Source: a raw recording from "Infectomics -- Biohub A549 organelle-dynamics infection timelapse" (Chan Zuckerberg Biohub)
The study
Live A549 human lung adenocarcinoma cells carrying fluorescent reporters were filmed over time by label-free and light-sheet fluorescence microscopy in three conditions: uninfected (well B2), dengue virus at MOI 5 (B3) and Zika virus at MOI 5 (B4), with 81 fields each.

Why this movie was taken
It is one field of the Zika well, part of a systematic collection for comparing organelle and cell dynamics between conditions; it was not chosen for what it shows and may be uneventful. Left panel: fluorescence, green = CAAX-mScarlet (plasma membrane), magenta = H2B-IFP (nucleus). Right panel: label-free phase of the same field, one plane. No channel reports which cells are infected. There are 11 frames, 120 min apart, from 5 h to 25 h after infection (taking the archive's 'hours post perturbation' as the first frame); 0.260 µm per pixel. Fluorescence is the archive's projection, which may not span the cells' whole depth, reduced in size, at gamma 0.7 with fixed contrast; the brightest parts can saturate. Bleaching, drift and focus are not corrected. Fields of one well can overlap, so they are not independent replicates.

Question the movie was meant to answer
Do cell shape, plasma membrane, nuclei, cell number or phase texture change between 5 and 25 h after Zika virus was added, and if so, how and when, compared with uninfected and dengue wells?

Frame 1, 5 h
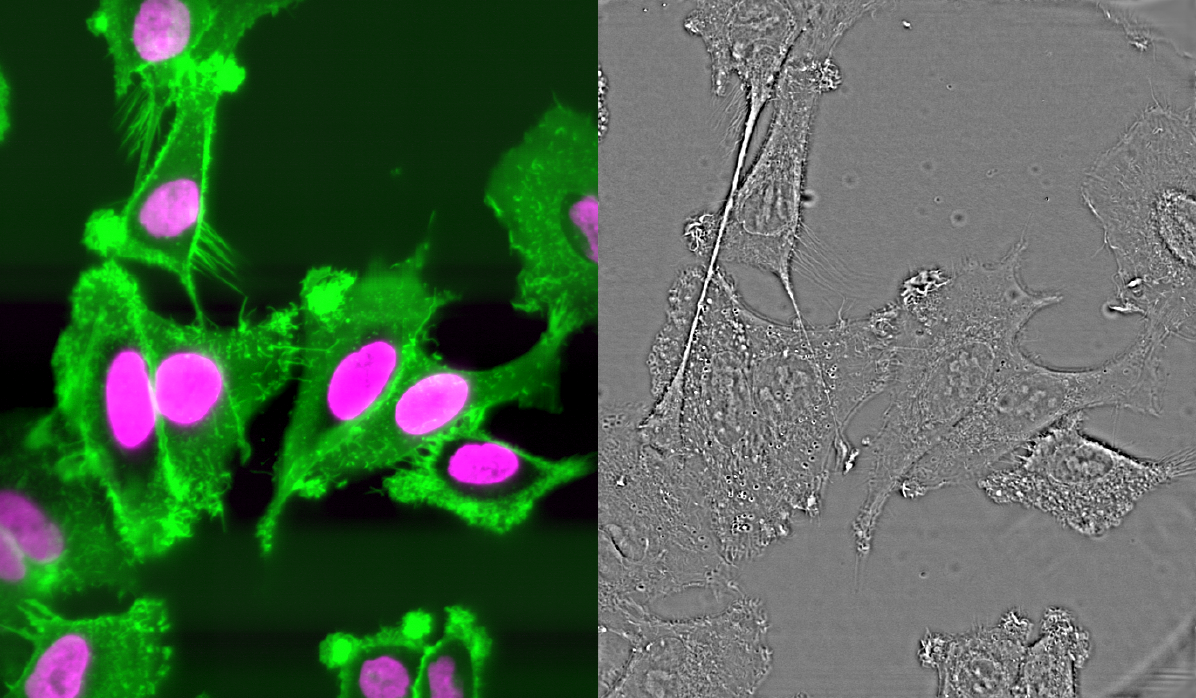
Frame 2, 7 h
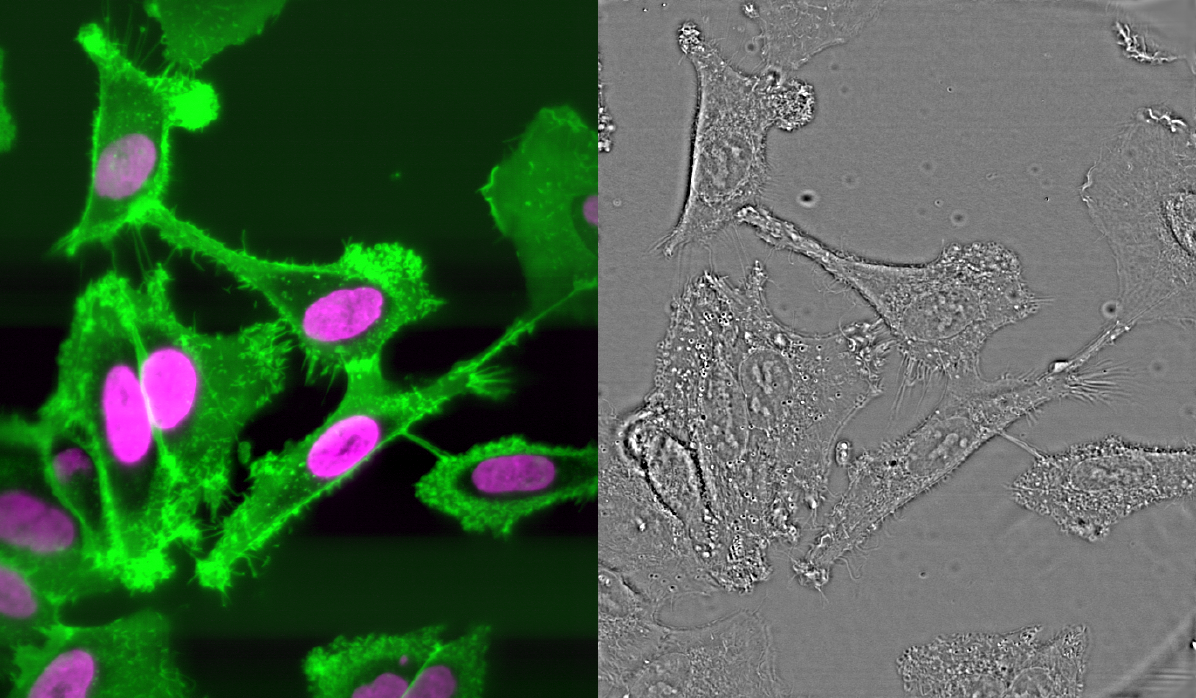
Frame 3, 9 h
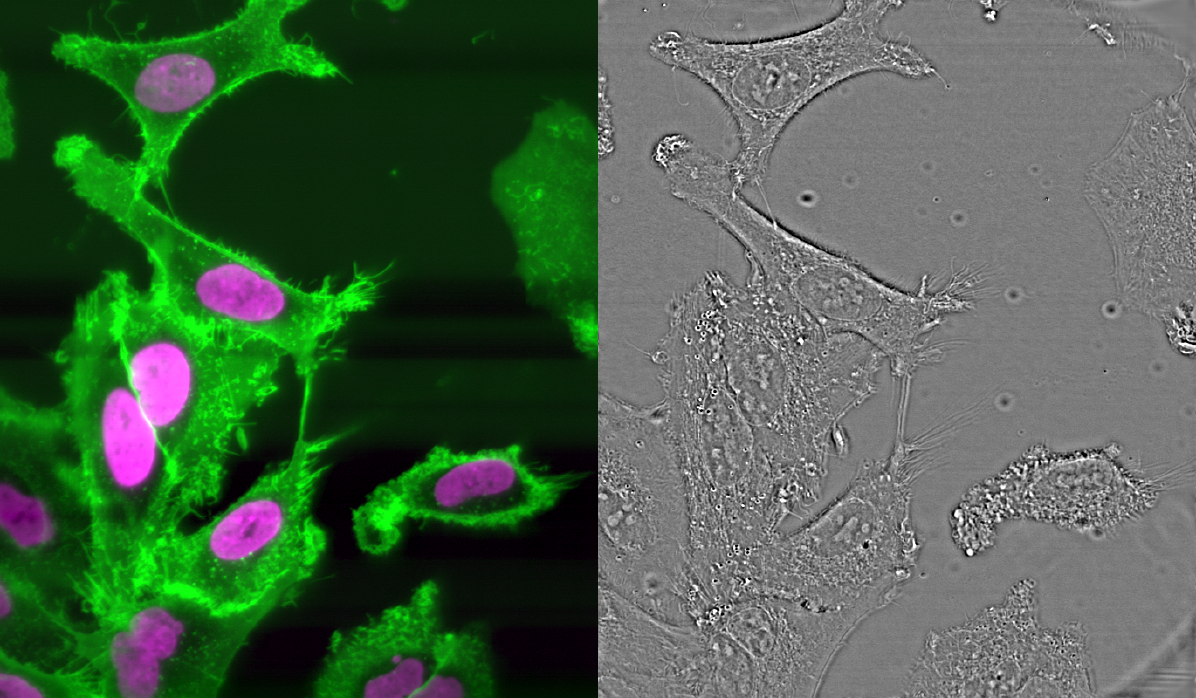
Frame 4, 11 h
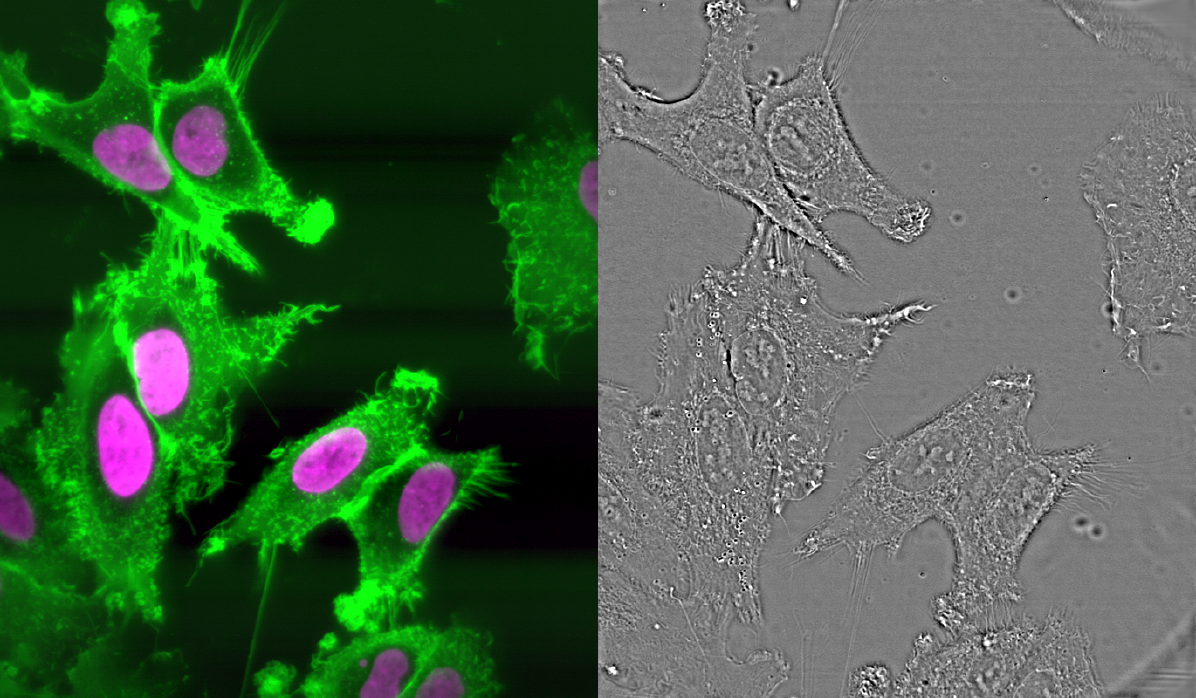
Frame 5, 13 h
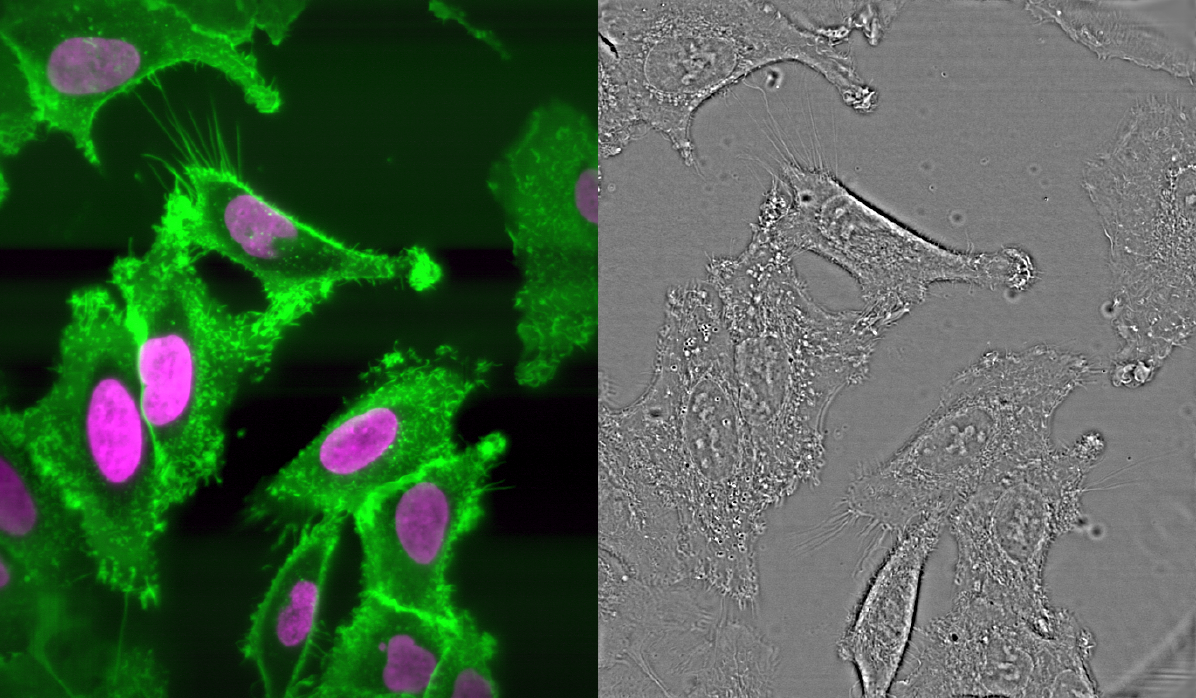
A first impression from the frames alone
Nuclei nearly stop travelling after about 17 h although cell edges remain active. From 5 to 15 h nuclei shift by about their own length or more between some frames. From 17 to 25 h the travelling cell's nucleus stays almost in place, still beside open substrate, while its processes extend and withdraw. The forked and elongated cells also shift little until the elongated one moves at 25 h. This qualifies the notes' phrase 'keep migrating': protrusion continues but translocation seems to slow. Infection, light dose, stronger adhesion or chance could explain it. The uppermost cell kept moving until 23 h, so the slowing is not universal.

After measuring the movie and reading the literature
Cells slow in all wells, perhaps more with Zika
Over a day of filming, lung cancer cells given Zika virus moved their nuclei less and less while their edges stayed active; uninfected and dengue-treated cells also slowed, perhaps less strongly, so these few movies cannot say whether Zika adds anything.

Two tests needed for a Zika claim could not be run: identifying infected cells, and replicate wells. The comparisons that could be run disagree.

The reader saw something real. In this Zika field the travelling cell carried its nucleus 18-41 µm per two hours up to 13 h, then 12.5 and 8.5 µm, and only 1.3-4.6 µm after 17 h. Its ends still moved by several micrometres beside empty substrate, estimated by hand in this one cell. The uppermost cell slowed later, and the elongated cell was never fast and moved 15 µm at the last step. The slowing is gradual from about 13 h. A second fast cell became a fragmented body by 17 h. Across the field the median step fell from 9.6 to 4.1 µm; nuclear overlap, which needs no tracking, rose from 0.38 to 0.59. Drift was below a pixel. Depth projection cannot produce shifts of tens of micrometres, though two-hour sampling hides back-and-forth motion.

The slowing is not confined to Zika. Late median steps are lower in 6 of 6 fields: three Zika, two uninfected, one dengue; one uninfected field is not significant. Sparse cells slow too, so crowding is not the whole cause. This field stands out mainly because it starts fastest.

Is Zika stronger? Among matched nuclei, no difference shows: late/early ratios are 0.65, 0.74 and 0.66 for Zika, uninfected and dengue. But that method discards more late nuclei outside Zika. Measures that avoid this point the other way: overlap rises by 0.20-0.23 in three of three Zika fields and 0.10-0.15 in three of three others, and equal-sized markers give the same ranking (0.20-0.21 against 0.09-0.12, p=0.05, the smallest attainable). Counting lost nuclei as fast, only the Zika fields show a clear fall. By eye, many lost nuclei in the uninfected fields are dividing, overlapping or wrongly split, with some true moves. So proliferation and segmentation explain part of the contrast, by an amount I could not determine.

I conclude that time-dependent slowing is likely general, and an additional Zika-well effect is possible but unproven. Cause is untested: settling, medium, light and infection all remain. Light intensity alters motility in PC3 cells (PMC8718804), the nearest paper opened. The record reports no motility and has no paper; my searches found no A549 migration measurement under Zika. Hand-corrected tracking across all 81 fields per condition, excluding divisions, in replicate wells would settle it.

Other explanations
1. Extra slowing in the Zika well caused by infection, about 20-25%. For and against as above. Also late steps above 10 µm are 8% in Zika, 18% in uninfected, but 6% in dengue. Needed and not possible here: infection marker, replicate wells, all 81 fields.
2. Difference of wells or of proliferation. Uninfected field 007002 fills from 20 to 27 detected nuclei and contains divisions, which lowers overlap without faster migration. Plausible for part of the Zika/other difference; not separated.
3. Crowding as the cause of slowing. Against: cells with 2 or fewer neighbours within 45 µm also slow (Zika 8.3 to 4.4, uninfected 8.0 to 5.8, dengue 7.1 to 2.7 µm); main-field neighbours 1.4 to 1.2. For: early Zika cells with 3 or more neighbours are already slower (5.2 µm).
4. Cumulative light or medium ageing. Fits all wells and the signal loss; no unlit control, untestable. Strong blue light slows PC3 cells (PMC8718804).
5. Survivor and chance effects in this field. One fast cell died; the main early median is the highest of six (9.6 against 5.5-7.6 µm) and the late one ordinary (4.1, others 3.6-6.1). Exaggerates the change; cannot explain track 3 or other fields.
6. Anchoring of track 3 on three processes: seen as shape only; adhesion not imaged.
7. Drift, projection or tracking artefact: unlikely for the main movie. A depth projection could change apparent nuclear outline but not shift a centroid by tens of µm. Two-hour sampling gives net steps and can hide back-and-forth motion.

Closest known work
Nearest opened: PMC8718804 (passages): PC3 cancer cell speed over 24 h depends on excitation intensity and falls at high blue light. Same: cell speed in a cancer line under time-lapse fluorescence. Differs: cell line, widefield blue light, no virus; the passages read do not show speed falling within a recording.
PMC9084912 (passages opened): density raises speed in HCC38 and not in Hs578T, driven by pseudopods. Same: protrusion, density and speed. Differs: no virus, not A549.
PMC7381349 (searched for motility terms): Zika organelle reorganisation; the one passage returned concerns mitochondria, not migration.
PMC6039982 (abstract only): A549 single-cell tracking under a toxin; no virus.
PMC6988830 (abstract only): giant-virus-infected amoebae have altered motility.
Left as new: only the unproven possibility of extra slowing of A549 cells in a Zika well. Searches found no such measurement.

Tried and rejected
My first conclusion, that the proportional fall was the same in all conditions, was narrowed: it rested on matched nuclei only, and checks went against it.
Intensity-weighted automatic linking gave mean late/early ratios of 0.38, 0.56, 0.51 (Zika), 0.70, 0.80 (uninfected), 0.99 (dengue), also against equality; several large late steps were swapped neighbours, judged from the label sheets, so I replaced it with mutual nearest neighbours plus an area gate. The paired-track counts still use those links.
Cell-footprint overlap from phase texture failed in confluent fields. Three listed movies were not opened (limit of five).

